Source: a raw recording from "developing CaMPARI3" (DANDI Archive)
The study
CaMPARI is a fluorescent calcium sensor that violet light converts permanently from green to red while calcium is high. Its fluorescence also dims reversibly on binding calcium, opposite in sign to GCaMP. Candidate variants were expressed in mice with viral vectors and compared by two-photon imaging of visual cortex.

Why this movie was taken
It is one of many recordings made to compare variants. Living mouse phpV12-4 expresses CaMPARI1 variant 12 after retro-orbital injection of a PHP.N-capsid virus. Imaging was at 950 nm, about 100 µm deep by the recording's name, during visual stimulation of unstored type and timing. Left: fluorescence, fixed contrast. Right: same area, fall below each pixel's 85th percentile over the clip, in noise units (1 black, 10 white); whiter means dimmer than baseline. The clip covers 0 to 59.6 s in 150 frames, 0.4 s apart, each averaging 12 raw frames, with smoothing in time and space. The crop and excerpt were placed using the authors' traces, so are not a random sample. Flickering mottle is noise; uncorrected tissue movement, bleaching, stray light or vessel shadows can also show. No scale; orientation may be rotated or mirrored.

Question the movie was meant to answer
Does the sensor's fluorescence change locally during the recording, and if so where, when and for how long?

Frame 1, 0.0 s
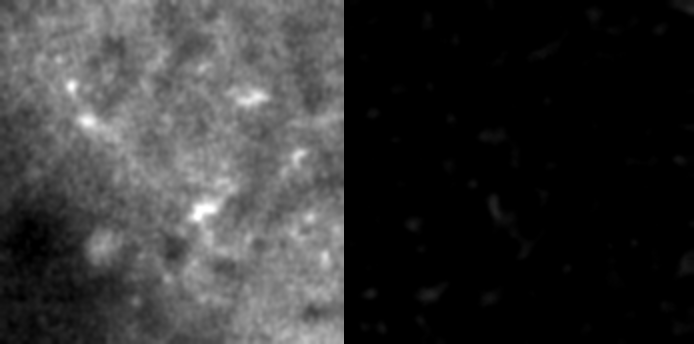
This is superficial visual cortex in a living mouse, where dendrites, axons and some cell bodies contain CaMPARI delivered through the blood by a virus. When a neuron fires, voltage-gated channels admit calcium, and active synapses can raise it locally in dendrites; pumps and exchangers then clear it. Calcium binding dims this sensor, so activity should appear as a reversible loss of fluorescence, with recovery as calcium falls. The recording probes whether such dips occur during visual stimulation, whose timing is unknown here. Permanent conversion would need violet light, which is not described for this clip.

The labelled tissue is mostly a diffuse neuropil mesh, too fine to resolve into single processes. A few bright, elongated spots are probably dendrite segments or other strongly labelled processes, and a rounded body beside the dark region may be a soma. The small dark gaps could be unlabelled cell bodies or capillaries; the broad dark region is probably the shadow of a surface vessel.

At this moment, the sensor is near its bright baseline almost everywhere, consistent with low calcium, although this baseline is relative to the clip. The faint curved dimming beside the brightest process is too weak to separate from noise or slight tissue movement.

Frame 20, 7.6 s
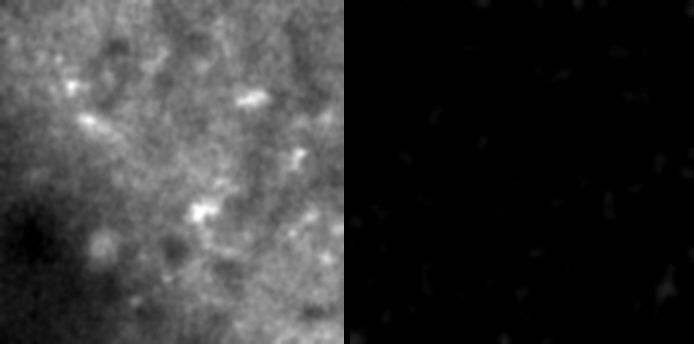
The neurons and neuropil here stay close to their bright, low-calcium baseline for these first 7.6 s, with no dip that stands out from noise. The brightest processes and the rounded probable soma keep their brightness and shape, so none shows a calcium rise large or long enough to register. The faint curved dimming beside the brightest process shrank to a small patch by 0.8 s and was gone by 1.6 s, which fits noise better than a calcium event.

Between about 4 and 6.4 s, faint dim patches became slightly more common in the neuropil on the side away from the vessel shadow, then thinned out by 7.6 s. They were scattered and followed no single process, so they do not count as a response. Weak synaptic activity spread over many fine processes could look like this, but so could a small change in brightness: the whole field lost only about 1.5%. Silence in the sensor also does not prove silent neurons: brief, sparse spiking could be lost in the averaging.

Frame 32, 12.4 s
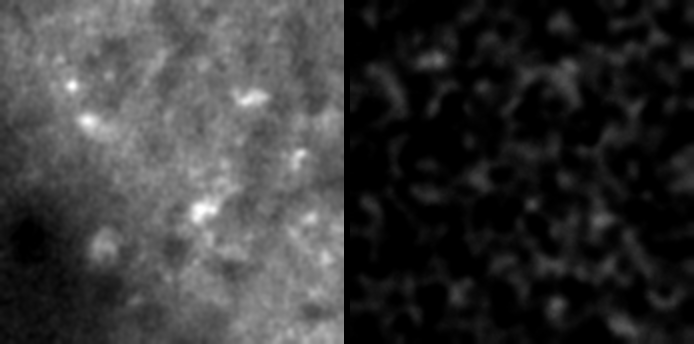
The neuropil as a whole begins to dim slightly at the end of this interval, the first change here to stand above the earlier flicker. A weak, scattered dimming at 9.2 s had mostly faded by 10.8 s; by 11.6 s faint patches spanned the tissue, and at 12.4 s they are denser and somewhat stronger, though still low on the noise scale: the field has lost about 2% since 10.8 s. No single process stands out as the source, and the probable soma is not dimmed at all.

Calcium rising together in many fine dendrites and axons, as when a visual stimulus or an arousal change drives a local network, could produce this. But bright processes and plain neuropil fade by nearly the same fraction, and the tissue neither moves nor blurs measurably. That pattern suits a change in the light reaching or leaving the tissue better than a focus shift. Blood in dilating surface vessels is one candidate: in mouse visual cortex, gratings lowered even calcium-insensitive GFP signals, which was attributed to blood absorption [PMC12119086]. Whether the dimming deepens, recovers or sharpens onto particular cells should help separate these.

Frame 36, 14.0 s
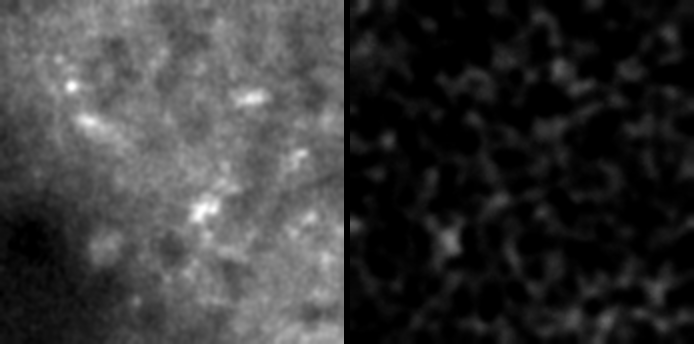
The rounded probable soma beside the vessel shadow now dims, the first change to settle on one cell-like structure. It loses contrast in the fluorescence from 13.2 s, and a compact dip over it stands out at 13.6 s and is still there at 14.0 s, at a moderate noise level. If this is a neuron, a short burst of spikes probably opened its voltage-gated channels, and calcium is binding the sensor faster than pumps clear it. Whether a stimulus drove it cannot be told.

The wider neuropil dimming did not deepen; it held at nearly the same level while its patches shifted from place to place. The soma has lost about 7% of its fluorescence since 12.0 s while the field has barely changed, so the dip is its own and not part of that shared dimming. The tissue has not moved measurably, by less than a hundredth of the soma's width, so sideways movement is an unlikely cause. Recovery while the surroundings stay steady would favour calcium.

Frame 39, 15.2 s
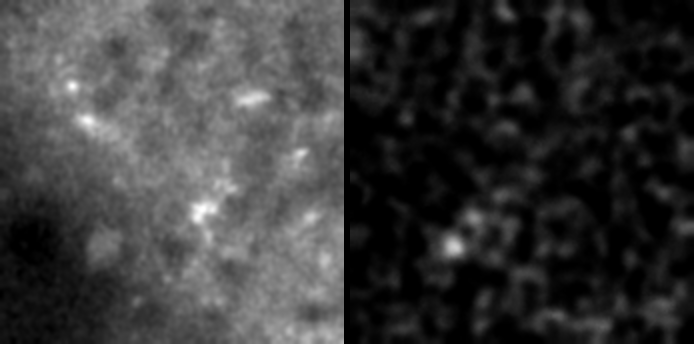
Calcium in the probable soma beside the vessel shadow is most likely still climbing. Its dip barely changes to 14.4 s, then strengthens at 14.8 s and is strongest at 15.2 s, well up the noise scale and rounded within the cell outline. The body stays visible, so the dimming is partial. A rise lasting over 1.5 s suggests repeated spiking that admits calcium faster than pumps remove it, although slow sensor kinetics and the smoothing would also stretch a shorter burst.

The bright processes hold their shape and position while this body dims, which weakens the movement explanation, though a small local focus change remains possible.

A second, weaker spot appears at 15.2 s in the neuropil just beside the soma. It could be a dendrite of the same cell or a neighbouring process, but it is too new to separate from noise. The wider neuropil shows only shifting flicker, so the response is confined, so far, to this cell. Recovery is still the missing test.

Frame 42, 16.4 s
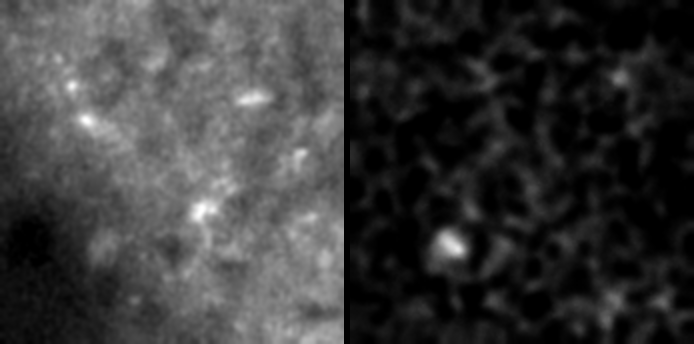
The probable soma now seems to hold its calcium high rather than still climbing: its dip strengthens from 15.2 to 15.6 s, then stays near that level through 16.4 s, and the body itself looks fainter against its surroundings. Channel entry and pump-driven removal may be roughly in balance, as during continued spiking, though slow calcium release from the sensor and the smoothing could also hold the signal up.

The dip is elongated at first, then broadens, with a weaker flank spreading over more of the cell by 16.4 s. Calcium filling the cytoplasm would do this. A small shift would more likely leave a thin rim at one edge, and the bright processes stay in place.

The second spot beside the soma peaks at 15.6 s and largely fades by 16.4 s, while the soma stays dim. A thin process could clear calcium faster because of its high surface-to-volume ratio, but nothing shows it belongs to this cell, and noise remains possible. The soma itself has not recovered.

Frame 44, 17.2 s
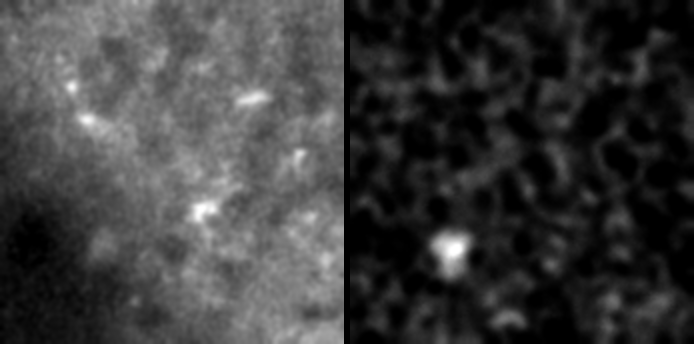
Calcium in the probable soma rises again rather than holding level, so the balance suggested at 16.4 s was only a brief pause. Its dip strengthens at 16.8 s and again at 17.2 s, when the core reaches the top of the noise scale, where further growth cannot be seen. Renewed or continuing spikes probably admit calcium faster than pumps and exchangers clear it. Slow sensor kinetics and the smoothing could stretch the rise, but the dimming has now lasted about 4 s, which favours sustained firing over one brief burst.

The weaker flank has also strengthened, so the dip now covers most of the cell outline, as expected if calcium fills the cytoplasm. The bright processes stay in place, making a sideways shift unlikely, though a local focus change is still possible.

The second spot beside the soma is gone by 17.2 s, so it did not share the cell's sustained rise. The neuropil dims very slightly too, by about 0.5%, but the soma loses over 2% in the same time, so the renewed fall is mainly the cell's own. It shows no recovery yet.

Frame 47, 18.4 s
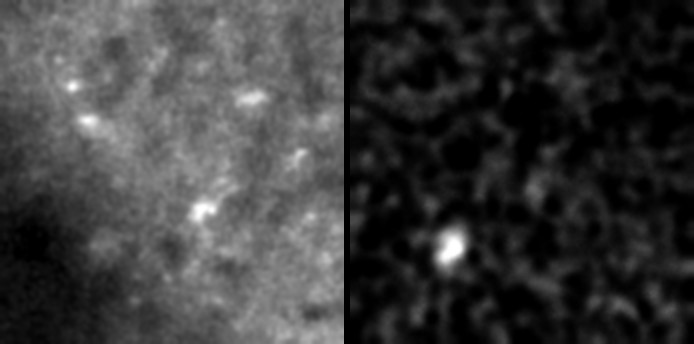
The probable soma keeps its calcium high, with no sign of recovery about 5 s after its dimming began. The strongest part of its dip enlarges from 17.2 to 18.0 s, then changes little to 18.4 s. That core has reached the top of the noise scale, but the fluorescence itself has not bottomed out: it is lowest at 18.0 s, about 14% below its level at 12 s, and level at 18.4 s. Calcium has therefore probably stopped climbing. Continued spiking, with channel entry roughly matching removal by pumps and exchangers, is the likeliest cause, although slow calcium release from the sensor could prolong the dimming.

The dip changes shape within the cell from frame to frame. The flank facing the vessel shadow does not simply recede: one part weakens while the part next to it strengthens, leaving a compact oval. With noise this large, such changes do not map where calcium sits in the cytoplasm.

The bright processes stay in place and the surrounding neuropil only flickers, so the response remains local. A shared tissue movement is unlikely, but only recovery can show that this dip is reversible.

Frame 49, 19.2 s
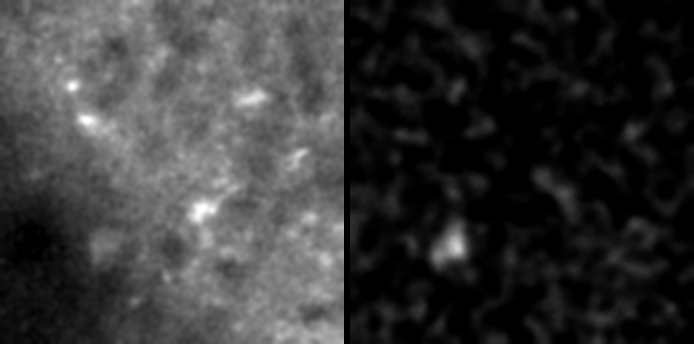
Calcium in the probable soma has started to fall, the first sign of recovery since its dimming began about 6 s ago. The saturated core of the dip shrinks by 18.8 s, and by 19.2 s the whole dip has weakened to a moderately high noise level, while the body looks a little clearer in the fluorescence. Firing has probably slowed or stopped, so pumps and exchangers now remove calcium faster than channels admit it, and the sensor brightens as it releases calcium. The decline is quicker than the stepwise rise, which argues against sensor release so slow that it alone sustained the plateau.

Recovery is partial: the side away from the vessel shadow remains dimmest, with a weaker lobe toward the shadow. The neuropil also brightens slightly at 19.2 s, so a small shared fluctuation may add to the change, but it is much smaller than the soma's. Bright processes stay in place, favouring reversible calcium binding over movement or bleaching. A faint band in the neuropil remains within flicker.

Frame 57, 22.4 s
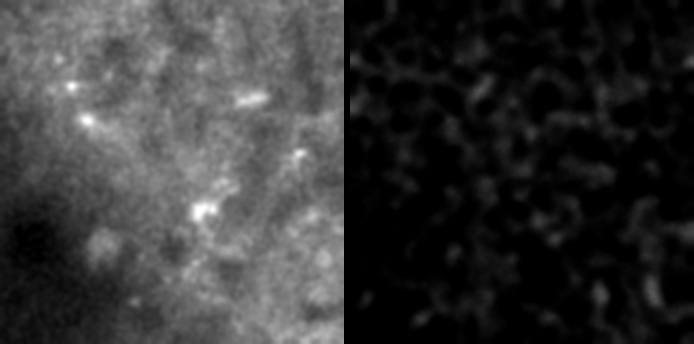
The probable soma has cleared most of its calcium and returned close to its bright baseline, which supplies the recovery test missing so far. Its dip weakens through 19.6 s, is still the clearest cell-sized dip in the field at 20.0 s and just visible at 20.4 s, and reaches flicker level by about 21.2 s. Firing has probably stopped, so pumps and exchangers have emptied the cytoplasm and the sensor has released its calcium. Relative to the field, about nine-tenths of the loss is recovered by 21.6 s, and the rounded body is distinct through 22.4 s.

The response lasted about 8 s, or 5 to 6 s at half its depth. It rose slowly in steps but lost half its depth within about 2 s of 18.4 s, so sustained firing, rather than slow sensor release, probably set its length.

Such a recovery rules out bleaching as the cause of the dip. A local focus change is now unlikely, because nearby processes never shared it. The neuropil brightened too by 20.4 s, by about 2%, far too little to account for the soma's recovery.

A faint, diffuse neuropil dimming returns at 22.0 to 22.4 s, much as at 12.4 s. No movement accompanies it, so a shared change in light or weak network activity are the likelier readings.

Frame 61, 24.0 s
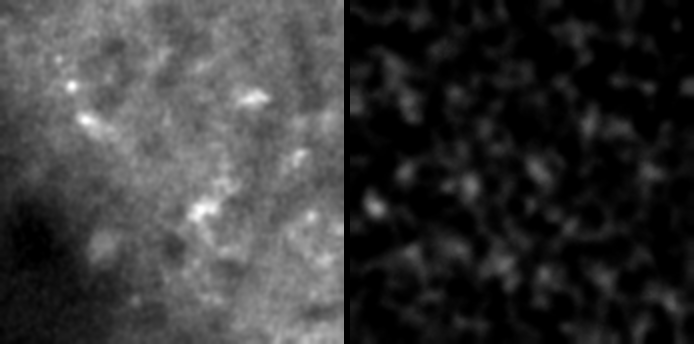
The probable soma dims weakly again, though no second sustained burst is evident. Its outline remains clear, but from 22.4 to 24.0 s it loses about 3% while the field loses 0.5%, which puts it among the dimmest areas of its size by 24.0 s. A few spikes could load the cytoplasm this lightly. The dip is only about a quarter of the first response and close to the noise, so it stays a possibility.

The neuropil continues to dim in scattered patches, which become fewer but more distinct from 23.2 s. The strongest, at the margin of the vessel shadow, builds over three frames to a moderate noise level and overlies no visible process. A small dendrite or axon admitting calcium could do this, but noise where little light returns is as likely. A shift of the shadow's edge is a poor explanation, because the tissue moves by less than a hundredth of the soma's width.

Bright processes and plain neuropil share the weak general dimming, which again suits a change in light as well as weak network activity.

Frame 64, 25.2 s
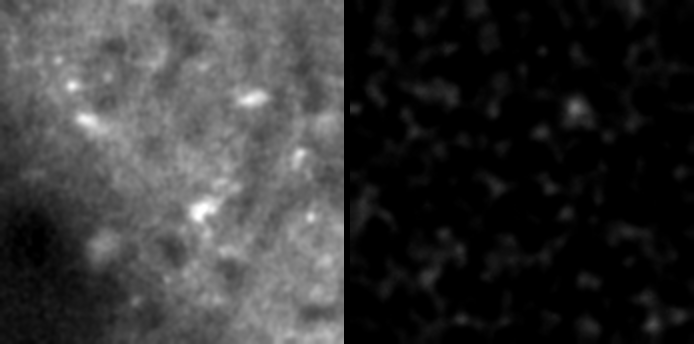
The neuropil returns toward its bright baseline, ending the weak dimming that began near 22 s. Its scattered patches thin out over 24.4 and 24.8 s and are sparse by 25.2 s, and the patch at the margin of the vessel shadow fades with them. That patch therefore gives no sign of a lasting calcium rise. If the shared dimming was weak network activity, pumps and exchangers would now be clearing calcium from many fine processes, but recovery this widespread fits a change in light reaching the tissue just as well.

The probable soma brightens only partly from its weak dip at 24.0 s: by 25.2 s it has regained about 2% while the field has regained 1%. It stays clear in outline, and nothing here resembles the depth of the first response.

One small spot, beside the end of the elongated bright process far from the shadow, becomes more distinct at 24.8 and 25.2 s as its surroundings recover, and reaches a moderate noise level. A neighbouring dendrite could be admitting calcium, but the spot lies off the process itself and other unlabelled spots have been as strong. Whether it strengthens in place will help decide.

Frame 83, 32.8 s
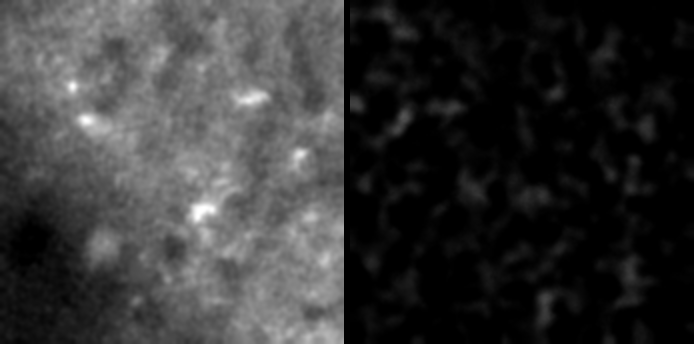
The neurons and neuropil stay near their bright, low-calcium baseline, with no local calcium rise that stands out from flicker. The small spot beside the elongated bright process is gone by 26.4 s instead of strengthening in place, so it was probably noise, or at most a brief event in a fine process.

The weak dip over the probable soma has also cleared by about 27 s, and the body remains rounded and distinct about 12 s after its main response ended. Its pumps and exchangers are probably holding resting calcium low, though isolated spikes could pass undetected. If a stimulus drove the first burst, either it has not recurred or the cell has not responded as strongly again.

The neuropil is brightest at about 26.4 to 27.6 s, dims faintly at 28.8 s, partly recovers by 30.4 s, then dims again through 32.8 s. The patches change place each time and follow no visible process. This wavering, of about 1% and shared by bright and plain tissue alike, fits small changes in light or blood absorption at least as well as weak network activity.

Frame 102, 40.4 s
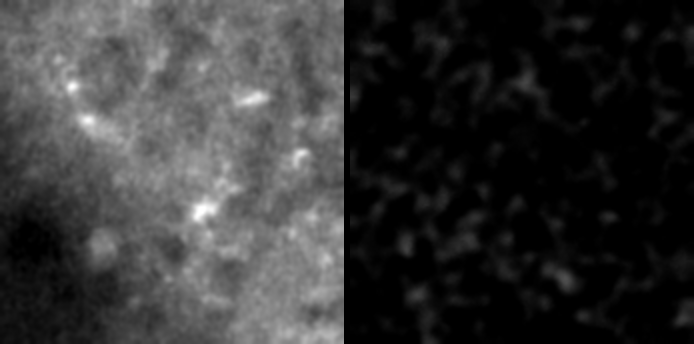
The probable soma shows weak, brief dips late in this interval, while the neurons and neuropil otherwise stay near their bright, low-calcium baseline. After a bright phase at 34.0 s the soma dims a little at 36.0 s, partly recovers, then dims again from 38.8 to 40.0 s and is easing by 40.4 s. At 39.2 s it is about 4% below its level at 38.0 s while the field has barely changed, and few areas of its size are dimmer. A few spikes admitting calcium could do this. The dip is about a third as deep as the first response at most, single patches elsewhere are nearly as strong, and the body stays rounded and distinct, so noise is not excluded.

The neuropil keeps wavering: dim patches are sparse at 34.0 s, denser at 35.2 s, sparse at 36.8 s, denser again by 39.2 s, and then thin slightly. They move between frames and follow no visible process, so small shared changes in light remain at least as likely as weak synaptic activity. The first burst therefore still stands alone as a sustained response. With stimulus timing unknown, the cell's quieter behaviour cannot show whether it ignored later stimuli or received none that suited it.

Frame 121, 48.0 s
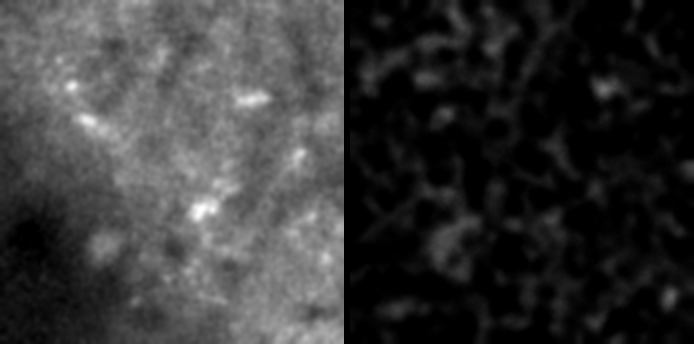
The probable soma may be admitting calcium again, in what could be its second clear response, about 26 s after the first ended. A weak dip over it grows from 46.4 s and is strongest at 46.8 to 47.2 s, when no other area of its size is as dim and the surrounding neuropil is steady. The soma has then lost about 3.5% since 45.2 s while the field has not dimmed. Renewed spiking could open its channels and begin to load the cytoplasm. Even so, the dip is at most about half as deep as the first response, and the body remains visible.

By 48.0 s the soma is already brightening a little, and its dip has spread into an uneven crescent over much of the outline. The neuropil dims only now, with small patches elsewhere as strong, so the crescent's shape is not a reliable guide to where calcium lies. The tissue shows no measurable shift through this time.

The weak dip near 40 s was fading by 40.8 s, and another over the soma at 42.8 s had eased by 44.0 s, so neither was a sustained calcium rise. A second burst would need to hold or deepen in place, as the first did.

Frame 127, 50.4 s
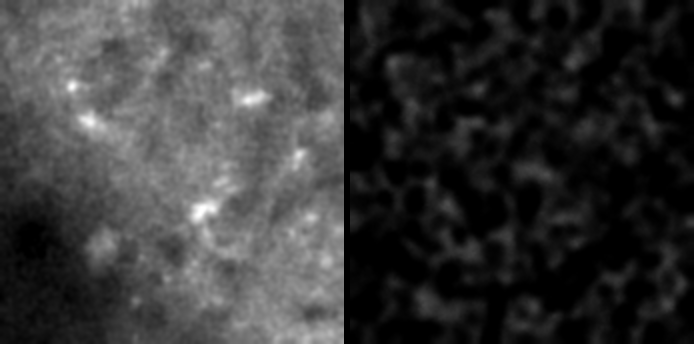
The probable soma does not go on to a second sustained calcium rise. The crescent over it weakens at 48.4 s, leaves only a faint remnant through 48.8 and 49.2 s, and is close to flicker level by 49.6 s, while the body stays rounded and distinct. The dip had already begun to ease before the neuropil reached its dimmest near 48.0 s, so the shared dimming does not explain it. A few spikes briefly loading the cytoplasm, with pumps then clearing the calcium over about 2 s, would fit, but the signal was small enough that noise cannot be excluded. The first burst, by contrast, went on building for several seconds.

The neuropil is near its bright baseline at 49.2 to 49.6 s, then dims weakly again across the tissue by 50.4 s. These patches are scattered, favour no visible process and include only faint flicker over the soma. Weak, distributed synaptic activity remains possible, but this again resembles the earlier wavering.

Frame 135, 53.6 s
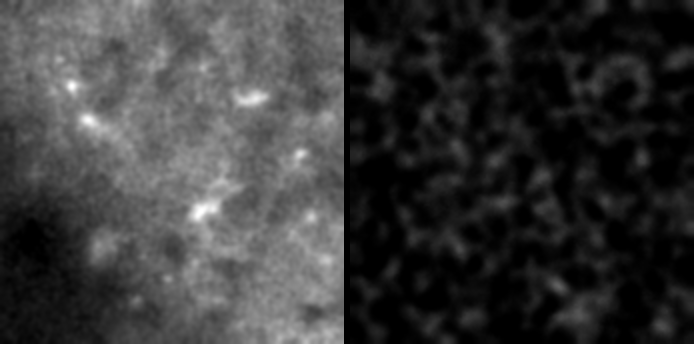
The neurons and neuropil stay near their bright, low-calcium baseline, with no new sustained local response. The weak dimming at 50.4 s peaks near 50.8 s, thins to a minimum at about 52.4 to 52.8 s, then returns in scattered patches by 53.6 s. This repeats the earlier wavering of about 1%, so weak synaptic activity remains no likelier than small shared changes in light or blood absorption. The probable soma remains rounded and distinct, over 30 s after its burst ended.

A faint, incomplete arc in the neuropil beside one bright process at 53.2 s becomes more ring-like at 53.6 s. Calcium rising in cytoplasm around a nucleus free of sensor could give a ring, but no cell body is visible there and it is as weak as the surrounding flicker. It would need to strengthen in place to count as activity. A short streak at the edge of the view, far from the vessel shadow, appears at 51.6 to 52.0 s and fades soon after, so it shows no lasting calcium rise.

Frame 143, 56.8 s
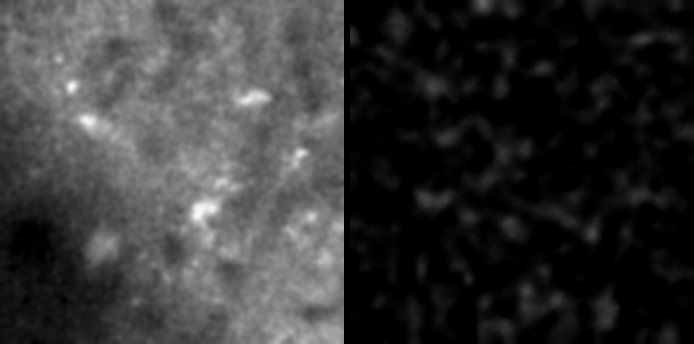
The probable soma shows at most a brief, weak calcium rise. A compact dip over one side of it appears by 54.4 s, is strongest at 54.8 s, persists at 55.2 s, fades by 55.6 s and is close to flicker level by 56.4 s. A few spikes could load the cytoplasm this lightly before pumps clear it, and the surrounding neuropil was brightening at the time, so the dip is not part of the shared dimming. Still, the body stays distinct, the dip is far below the first burst, and equally strong spots appear where no cell body is visible, so noise is as likely.

One of those spots is what remains of the faint ring: it becomes a partial arc and a compact spot at 54.0 s, is strongest at 54.4 s and is gone by 55.6 s. A dip of that shape gives no support for a cell with an unlabelled nucleus, though a short event in a fine process cannot be excluded.

The neuropil dimming peaks at 54.0 s and thins to sparse patches by 56.8 s. It affects bright processes and plain tissue alike, as before.

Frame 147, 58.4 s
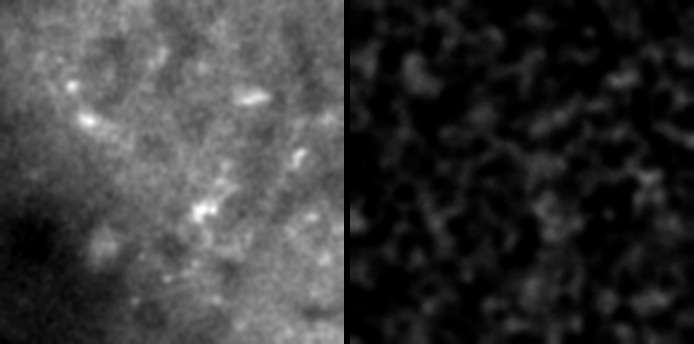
The brightest process shows a brief local dimming, which could be a short calcium rise or noise. A compact dip appears over it at 57.6 s, persists at 58.0 s and by 58.4 s has weakened into the surrounding mottle. The process loses about 4% beyond its level at 56.8 s, while the field changes by less than 1% up to 58.0 s. Calcium could enter a dendrite and be cleared this fast. Movement is a poor explanation: the process stays in place, and the tissue moves by less than a hundredth of the soma's width. However, spots as strong have appeared where no process is visible, and its signal stays well below the soma's first burst.

A weaker patch near the end of the elongated bright process far from the shadow lasts from 57.2 to 58.4 s. It lies off the process and changes shape, so it does not establish activity in a neighbouring dendrite.

The neuropil dims again in scattered patches by 58.4 s, like the earlier wavering. The probable soma stays distinct, with no second sustained response about 37 s after its burst ended.

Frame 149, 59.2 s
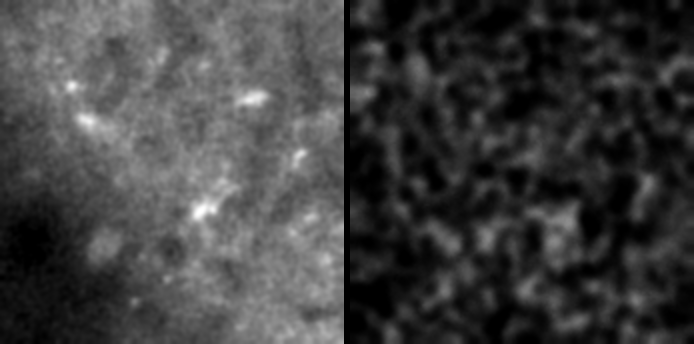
The neuropil dims more strongly across the tissue as the clip nears its end, with no single cell leading it. Patches are already denser at 58.8 s and strengthen by 59.2 s, especially around the brightest process and toward the probable soma. The field has lost about 2% since 57.2 s and is the darkest of the clip so far. Calcium entering many fine processes together could do this. However, bright processes and plain neuropil lose nearly the same fraction, and the tissue neither shifts nor blurs measurably, so a shared change in light, such as absorption by blood, fits at least as well. A slow fade of a few per cent since the start also makes the late dimming look stronger against the baseline.

The strongest patch sits mainly on the brightest process's flank and the adjoining neuropil rather than following its length, which gives little support for a dendritic calcium rise. A weak dip also overlies part of the probable soma, but neighbouring patches match it and the body stays distinct, so a second burst is not shown. Whether this dimming recovers cannot be judged yet. The soma's reversible response from about 13 to 21 s remains the only convincing local calcium event.

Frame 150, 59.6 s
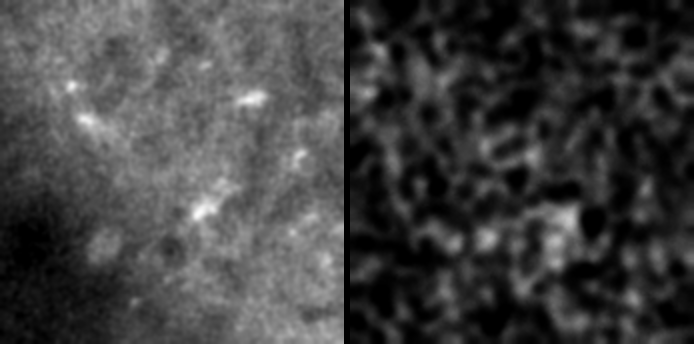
The neuropil's dimming continues into the last frame and becomes patchier rather than spreading as one response. The patch on the flank of the brightest process strengthens to a moderately high level, the strongest outside the soma in the clip, and ends sharply against a spot with no dimming. Calcium entering a small dendrite could dim one side alone. A sideways shift could also dim one flank while brightening the tissue next to it, but no shift large enough is measurable. Noise is the simpler reading: smoothing over fewer frames makes the last frame about a fifth noisier, which exaggerates such contrasts on top of the shared dimming.

The probable soma carries a weak arc and a compact spot on one side, and a stronger spot grows in the neuropil just beyond it. The body stays distinct, so a few spikes are possible but a second burst is not shown.

The clip ends before recovery can be tested. Only the soma's burst from about 13 to 21 s rose, held and reversed in place, making it the one convincing local calcium response.

